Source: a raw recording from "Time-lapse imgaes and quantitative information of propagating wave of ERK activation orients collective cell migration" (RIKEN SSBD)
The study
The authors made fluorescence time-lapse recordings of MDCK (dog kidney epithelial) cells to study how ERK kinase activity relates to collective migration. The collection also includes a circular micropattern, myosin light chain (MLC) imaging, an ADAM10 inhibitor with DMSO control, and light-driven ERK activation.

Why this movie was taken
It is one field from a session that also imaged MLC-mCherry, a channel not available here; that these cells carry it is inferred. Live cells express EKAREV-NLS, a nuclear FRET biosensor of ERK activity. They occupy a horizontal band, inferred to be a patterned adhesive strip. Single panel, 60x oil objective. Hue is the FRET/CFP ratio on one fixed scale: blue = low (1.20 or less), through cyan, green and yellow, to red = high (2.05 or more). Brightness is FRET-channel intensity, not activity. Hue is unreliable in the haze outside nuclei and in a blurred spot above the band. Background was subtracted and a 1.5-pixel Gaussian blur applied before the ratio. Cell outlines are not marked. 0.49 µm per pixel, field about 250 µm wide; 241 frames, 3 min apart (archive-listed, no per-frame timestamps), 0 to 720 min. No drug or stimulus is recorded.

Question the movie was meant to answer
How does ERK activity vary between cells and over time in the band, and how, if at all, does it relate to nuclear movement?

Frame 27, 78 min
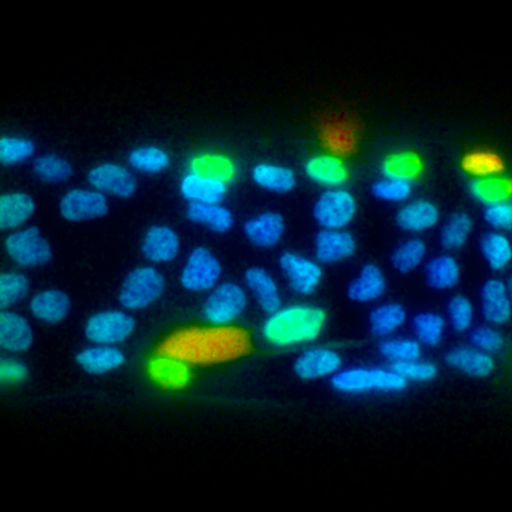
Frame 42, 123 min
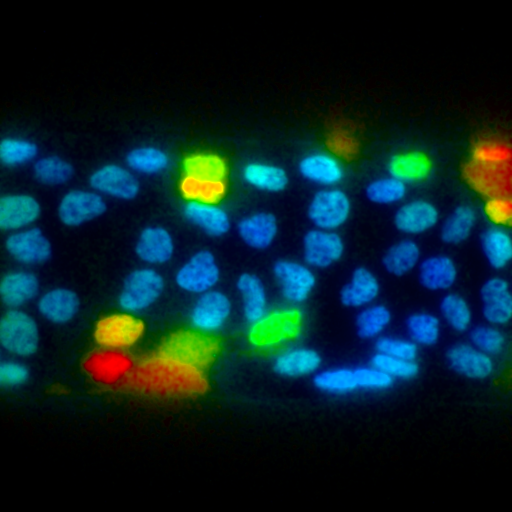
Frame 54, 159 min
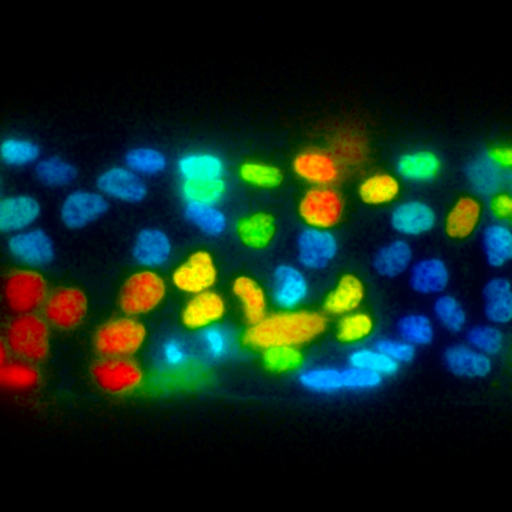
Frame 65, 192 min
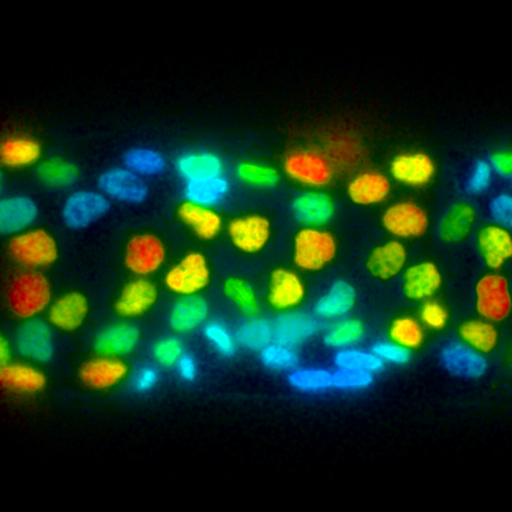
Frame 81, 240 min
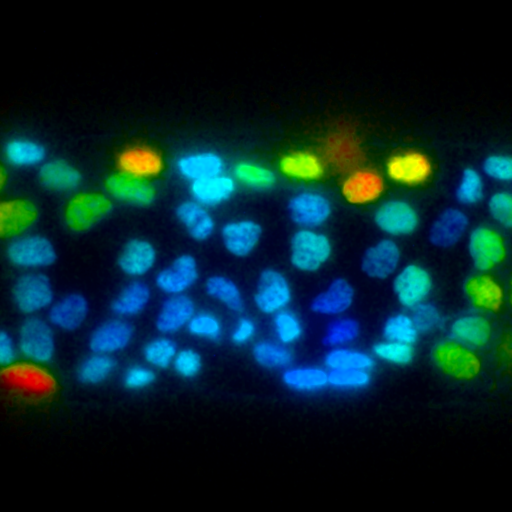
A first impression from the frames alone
A slow rise or raised plateau in biosensor ratio marks cells before mitosis. Seen: the large central nucleus falls with the others to about 60 min, but only to an intermediate level. It then climbs gradually through 78, 102 and 123 min, while nearly all its neighbours sit at the floor, and is high when the sensor escapes at about 144-147. The first lower mitotic cell and its small neighbour are likewise intermediate from about 39 min, before losing confinement at about 78 and 114. The left-end cell holds an intermediate level at about 348-411, pulses at 432-450, is still raised at 501-513 and is diffuse by 534-546. The central rise lasts over an hour, unlike the 6-12 min onset of ordinary pulses, and the two lower nuclei and the central one look unusually bright and smooth. Known: mitotic CDK1 can phosphorylate EKAREV. Inference: part of the mid-scale signal may be a G2 cell-cycle signal rather than ERK, or a real pre-mitotic change in ERK. Either way it could predict division and contaminate counts of active cells.

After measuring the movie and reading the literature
ERK sensor rises slowly before some divisions
In a sheet of kidney cells, an ERK sensor's signal climbed slowly for about an hour before four of five observed divisions (three of them cleanly measured), probably because the sensor also responds to the cell-division kinase CDK1, which was not tested here.

The tests that would name the kinase (MEK or CDK1 inhibition, a sensor mutant, a cell-cycle marker) cannot be run on these data, and the tests of specificity came out partly against the first reader's claim. What stands is narrower: a slow rise in sensor ratio preceded sensor escape in 4 of 5 divisions, 3 of them cleanly.

The five cells lose nuclear confinement and become diffuse, with small nuclei appearing afterwards; the first reader saw four. Cells A, C and E climb smoothly over about an hour; C goes from 1.50 at -60 min to 1.87 at -6 min while the population median stays near 1.35. B also climbs, but its neighbour's mitotic cytoplasm overlaps it late on, so some of that rise may be borrowed light. D, at the left end, was flat until about 25 min before escape, and its final rise is as quick as an ordinary pulse.

Slow rises are not unique to dividers. Ordinary pulses took a median of 9 min and the four dividers 30-48 min, but 16 of 185 ordinary pulses were also 30 min or longer. Only 4 of 20 slow rises therefore belonged to identified dividers, although tracking errors among the 16 were not cleared. The plateau fares worse: D held it for many hours, several non-dividers sit higher, and the other four have short histories during a field-wide decay.

After escape the ratio stays high, then falls over about 18 min in three of four cells measured. In the circular-pattern movie two of four hand-picked divisions show a clean late rise; the other two are weak. Two further movies showed no divisions in the frames sampled.

No projection is described. The supplied movie is a colour rendering of a blurred ratio; my values invert that colour, brightness is clipped in four dividers, and diffuse mitotic cells are dim. This could distort levels and B's overlap, but is unlikely to create A, C and E's gradual rise.

CDK1 is the likely cause (about 75%), by inference. EKAREV's peptide is phosphorylated by both CDK1 and ERK (PMC12702685). The nearest paper opened, PMC7615346, already describes a Cdk1-dependent late-G2 rise in ERK reporters, including a FRET one, in colorectal cancer cells. A real ERK contribution is not excluded. What is left as new is an MDCK example. A practical caution, also inferred: late-G2 and mitotic cells may be miscounted as ERK-active. The source paper could not be checked.

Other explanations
1. Real ERK rise in late G2/M (about 12% as main cause; a part-contribution is possible). For: ERK bursts in mouse skin associate with G2/M (PMC4337632); neighbours of dividing cells turn on soon after some escapes (frames 37-47; not tested). Against: a reporter made less sensitive to Cdk1 shows ERK falling just before mitosis in embryos (PMC7615346). Not separable from CDK1 with these data.
2. Optical or display artefact (about 6%). For: four of five dividers are display-clipped, B overlaps A's cytoplasm, and mitotic values come from dimmer diffuse cells. Against: by the record's description the ratio was computed before display, across non-dividers floor does not follow brightness (rho -0.04) or area (rho -0.25), and the rise also occurs in Figure1G.
3. Chance slow rises or wave arrival (about 7%). For: 16 of 185 ordinary pulses are as slow, D looks ordinary, a wave was reaching C's neighbours by -6 min. Against: 4 of 5 dividers are slow, compared with 16 of 185 ordinary pulses, though no formal test was run.
4. For the plateaus only: field-wide decay from the initial high state (A, B, C, E have 75-150 min of history) or a cell-specific floor (D). Likely contributors.

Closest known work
Nearest: PMC7615346 (opened: passages). It states that with an ERK FRET reporter and ERK-KTR, Cdk1-dependent reporter activity increased in late G2 in colorectal cancer cells (citing Ponsioen 2021). Same: sensor family and late-G2 timing. Different: cell type; here untreated MDCK. What is left as new: only the MDCK example and its time course.
PMC12702685 (opened: passages): EKAREV's peptide is phosphorylated by CDK1 and ERK; a CDK1 sensor was derived from EKAREV. Mechanism, no MDCK data.
PMC12008674 (opened: passages): gradual CDK1 rise through G2; no ERK sensor.
PMC4337632 (opened: passages): ERK bursts associated with G2/M in mouse skin; no NEBD-aligned ramp in the passages read.
PMC12706509 (opened: passages): lists EKAREV and EKAREN5; no CDK1 passage returned.
Ponsioen 2021 and Aoki 2013 were not opened.

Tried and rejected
Automatic tracking split the central nucleus, so dividers were re-followed by seeded local thresholding. That follower itself lost part of C around frames 12-17 (area 680), but C's ratio stayed at 1.44-1.46 there. Smoothness as a marker was rejected in four cells because of clipping. A nucleus that shrinks and hazes at frames 62-70 looks like extrusion or death and was not counted. Selecting large red nuclei in Figure1G found mostly ordinary pulses; large spread objects found mitoses. Doubling-time fits (8-44 min) depend on an assumed baseline and were dropped. Not run: individual review of the 16 slow non-divider rises, matched controls by history and position, tracing of every Figure1G division, a test of neighbour activation. My first draft called the observation confirmed and gave 4 of 4 repeats; both were narrowed on recheck.

